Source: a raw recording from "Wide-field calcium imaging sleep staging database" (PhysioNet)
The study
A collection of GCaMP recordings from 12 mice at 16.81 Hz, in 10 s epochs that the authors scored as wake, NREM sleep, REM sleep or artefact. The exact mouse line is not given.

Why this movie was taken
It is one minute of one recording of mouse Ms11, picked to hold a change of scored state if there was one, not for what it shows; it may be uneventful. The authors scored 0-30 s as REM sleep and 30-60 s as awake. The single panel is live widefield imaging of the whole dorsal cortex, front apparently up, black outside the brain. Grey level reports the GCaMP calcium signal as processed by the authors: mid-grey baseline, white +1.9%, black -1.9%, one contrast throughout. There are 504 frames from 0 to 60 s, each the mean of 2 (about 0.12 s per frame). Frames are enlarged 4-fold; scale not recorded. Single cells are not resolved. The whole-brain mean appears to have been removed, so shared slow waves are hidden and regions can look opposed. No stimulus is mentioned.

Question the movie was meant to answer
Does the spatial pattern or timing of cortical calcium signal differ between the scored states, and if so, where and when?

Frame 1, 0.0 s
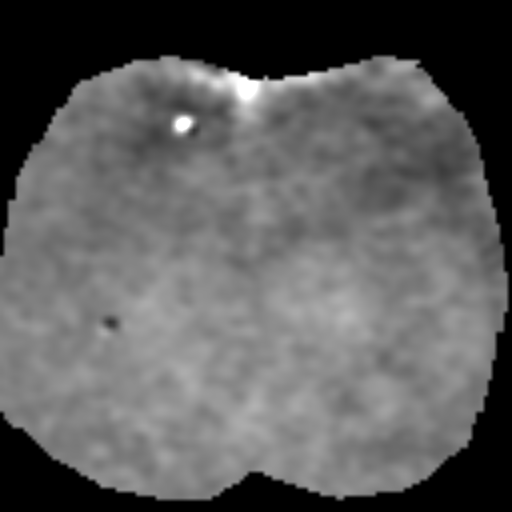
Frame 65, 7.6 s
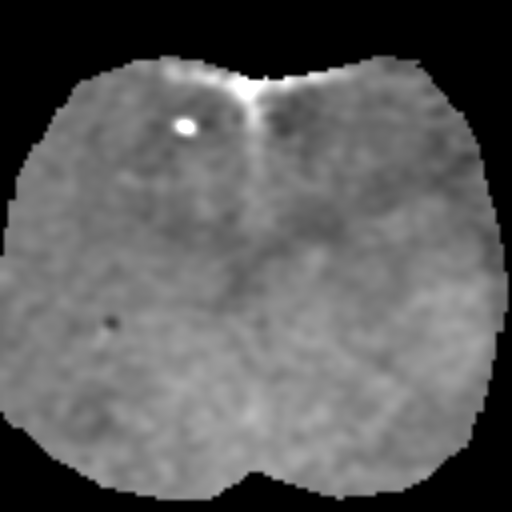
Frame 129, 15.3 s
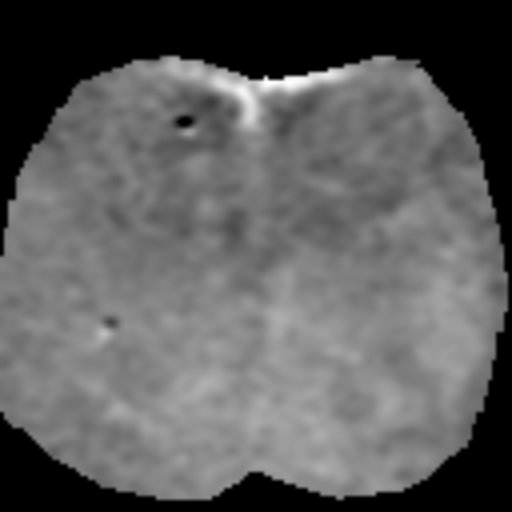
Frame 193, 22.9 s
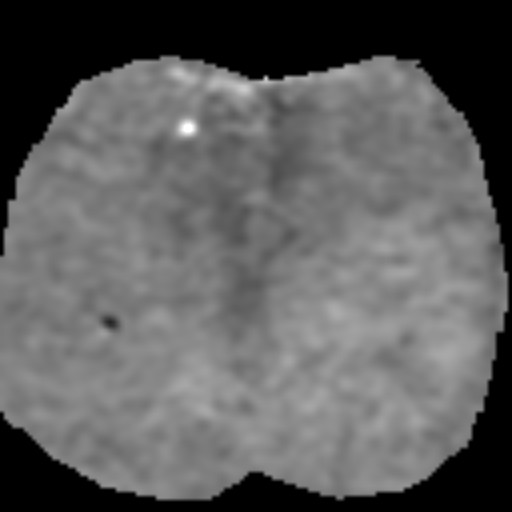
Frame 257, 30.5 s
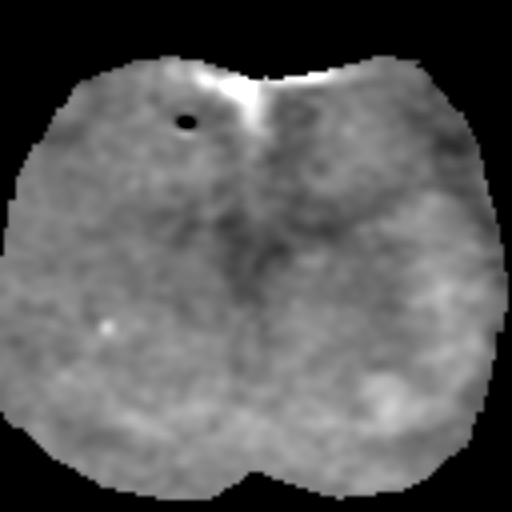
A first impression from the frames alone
A fast bilateral flicker of one cortical map outlives scored REM by about 12 s and then collapses. Seen: during REM both hemispheres wax and wane together several times a second, opposite to the midline (nearly flat at 19.3 and 19.8 s, clear at 19.6 and 20.0 s; faint at 30.8 s between stronger frames at 30.5 and 32.4 s). My measurements show the flicker continuing past 30 s and dropping to about a third of its REM size at 42-50 s. Inference: a shared thalamic, theta-linked or breathing-linked drive may persist after the score changes and then switch off. Only about 252 frames are distinct, so the effective rate is near 4 Hz. A faster rhythm, including heartbeat or theta, could therefore be aliased into this flicker.

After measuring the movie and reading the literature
Brain-wide flicker after REM, not REM-specific
In one minute from one mouse, a rapid left-right-matched brightening and dimming of the brain surface carries on for about 13 seconds after scored REM sleep ends and then drops, but the same pattern leads the signal in all three of this mouse's other minutes checked, and neither brain activity, pulse nor breathing can be ruled out as its cause.

What cannot be tested comes first. There is no EEG, EMG, pulse, breathing or calcium-independent trace, no native-rate data and no signal before mean removal. The cause of this flicker is therefore untested, and its persistence beyond REM rests on one transition in one mouse.

The flicker is real. One pattern holds 28% of the fast signal in scored REM, six times the next. Left and right posterior cortex agree at 0.86, and left opposes the midline at -0.83. The pattern still leads after 30 s, and its size breaks at 43.2 s (bootstrap 41.8-43.3 s).

Parts of the first account change. All 504 frames are distinct, so the rate is 8.4 Hz. No steady frequency is shown in REM. The size was not held until a switch-off: it fell from about 26 s, still in scored REM, and recovered at 34-38 s with an edge disturbance, probably movement, that explains 14% of the pattern at 30-44 s.

The pattern is not a REM pattern. It leads in 3 of 3 other minutes of this mouse, none with REM (0.95, 0.88, 0.85). The low level after 43 s is usual in fc7, which also has its own break in size during scored wake (gain 27.2, against 36.2 here).

Against my reading, this minute has the widest size range of the four (3.0-fold, against 1.3-2.1), the strongest break, and a mid-REM size above every control; 34-40 s is also at or near the top of the control range. So REM may raise the flicker, and some of the rise may outlast the score. In Ms5 and Ms4 the fast map hardly changes from NREM to REM (correlations 0.91-0.95), and its size peaks early in REM, then falls within it.

Could processing have made it? Mean removal can create the opposition, but only part is explained: midline and speck are strongly negative, as expected, yet the rim is uneven, which a pure shadow would not give. Frame averaging can fold faster signals in, pulse included; averaging again did not create or remove the fall. The excerpt was chosen to hold a state change, which leaves one event. Contrast was set per movie; I converted to percent before comparing.

The nearest paper opened, PMC9653484, found bilateral components with most oscillation power in REM. PMC5648115, at 16.8 Hz, names aliasing, breathing and heartbeat as candidates for its fast peaks. What is left as new is one unexplained 13 s persistence. I commit to a standing fluctuation of varying size, source unknown, and low interest.

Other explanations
Sources of the fluctuation, none tested directly.
1. Pulse or breathing left after correction, possibly aliased (about 40%). For: midline stripe has the largest SD (0.093%); broad spectrum up to the Nyquist limit in REM; map fixed across states; PMC5648115 gives aliasing, or respiration and heart rate, as candidate causes of its ~4 and ~8 Hz peaks. Against: no spectral line beat white noise in REM; no record to compare.
2. Neural activity present in all states, size varying with arousal (about 35%). For: bilateral map in wake, NREM and REM. Against: nothing decisive; not separable from 1 here.
3. REM-linked neural activity outlasting the score (about 15%). For: largest size in mid-REM, above all three controls; PMC9653484 reports most oscillation power in REM. Against: same map without REM in 3 of 3 movies; decline begins before the scored end; fc7 shows a similar break in wake; in Ms5 and Ms4 the fast mode falls during scored REM.
4. Movement alone (about 10%). For: edge disturbance at 34-40 s coincides with the recovery. Against: 14% of variance removed by edge components; map present at 0-30 s without disturbance. The edge test is imperfect, since in REM the edge itself carries the mode (R2 0.92).
Scoring in 10 s epochs could hide the true time of waking and is compatible with all four; a 13 s lag is longer than one epoch.

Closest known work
PMC9653484 (opened), the nearest. Cortex-wide calcium imaging of mouse sleep with global-signal removal and PCA. Same: mostly bilaterally symmetric components with fast fluctuations, highest oscillation power in REM (text; it cites Supplementary Fig. 9a, which I could not see), uncorrelated with EEG delta or slow waves. Differs: its REM pattern is visual and retrosplenial, while here the midline is opposite; 10 Hz. Left as new: one minute in which a standing pattern outlasts the REM score by about 13 s. I found no such account in the passages read, and did not read the whole paper.
PMC5648115 (opened). GCaMP6 imaging at 16.8 Hz; global signal regressed to remove motion and cardiac pulsation; ~4 and ~8 Hz peaks judged probably not GCaMP dynamics. Differs: anaesthesia against wake, no sleep.
PMC12119086 (opened). GFP controls show haemodynamic occlusion can rival sensor signals, with the sagittal sinus a suspected contributor. Differs: visuomotor behaviour, no sleep.
PMC12459234 (search result only): human EEG at awakening.

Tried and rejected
Duplicate frames: none. A tone in the mode: REM tests did not beat white noise; over the full 60 s the score 4.39 exceeds the null 95% of 3.97, but that series mixes states and movement. Speck as an optical-motion test: r -0.56 with the mode in REM, but random positions reach |r| 0.48 (95%) and 0.59 (99%), so suggestive only. Posterior edge as an independent motion reference in REM: not independent, R2 0.92. Map chosen from the main movie as the cause of its size range: no, maps from fc11, fc8 and fc7 give the same. Frame averaging as the cause: averaging pairs again keeps the map (0.99) and the fall (2.97 at 12-26 s, 1.28 at 43.2-54 s). Labels driving fast-mode size in Ms5 and Ms4: it is highest in the first 10-20 s of scored REM and then falls within REM, so labels alone do not set it, though REM onset coincides with the peak. My earlier statement that a size change 13 s from a label is unremarkable was too strong and is withdrawn.

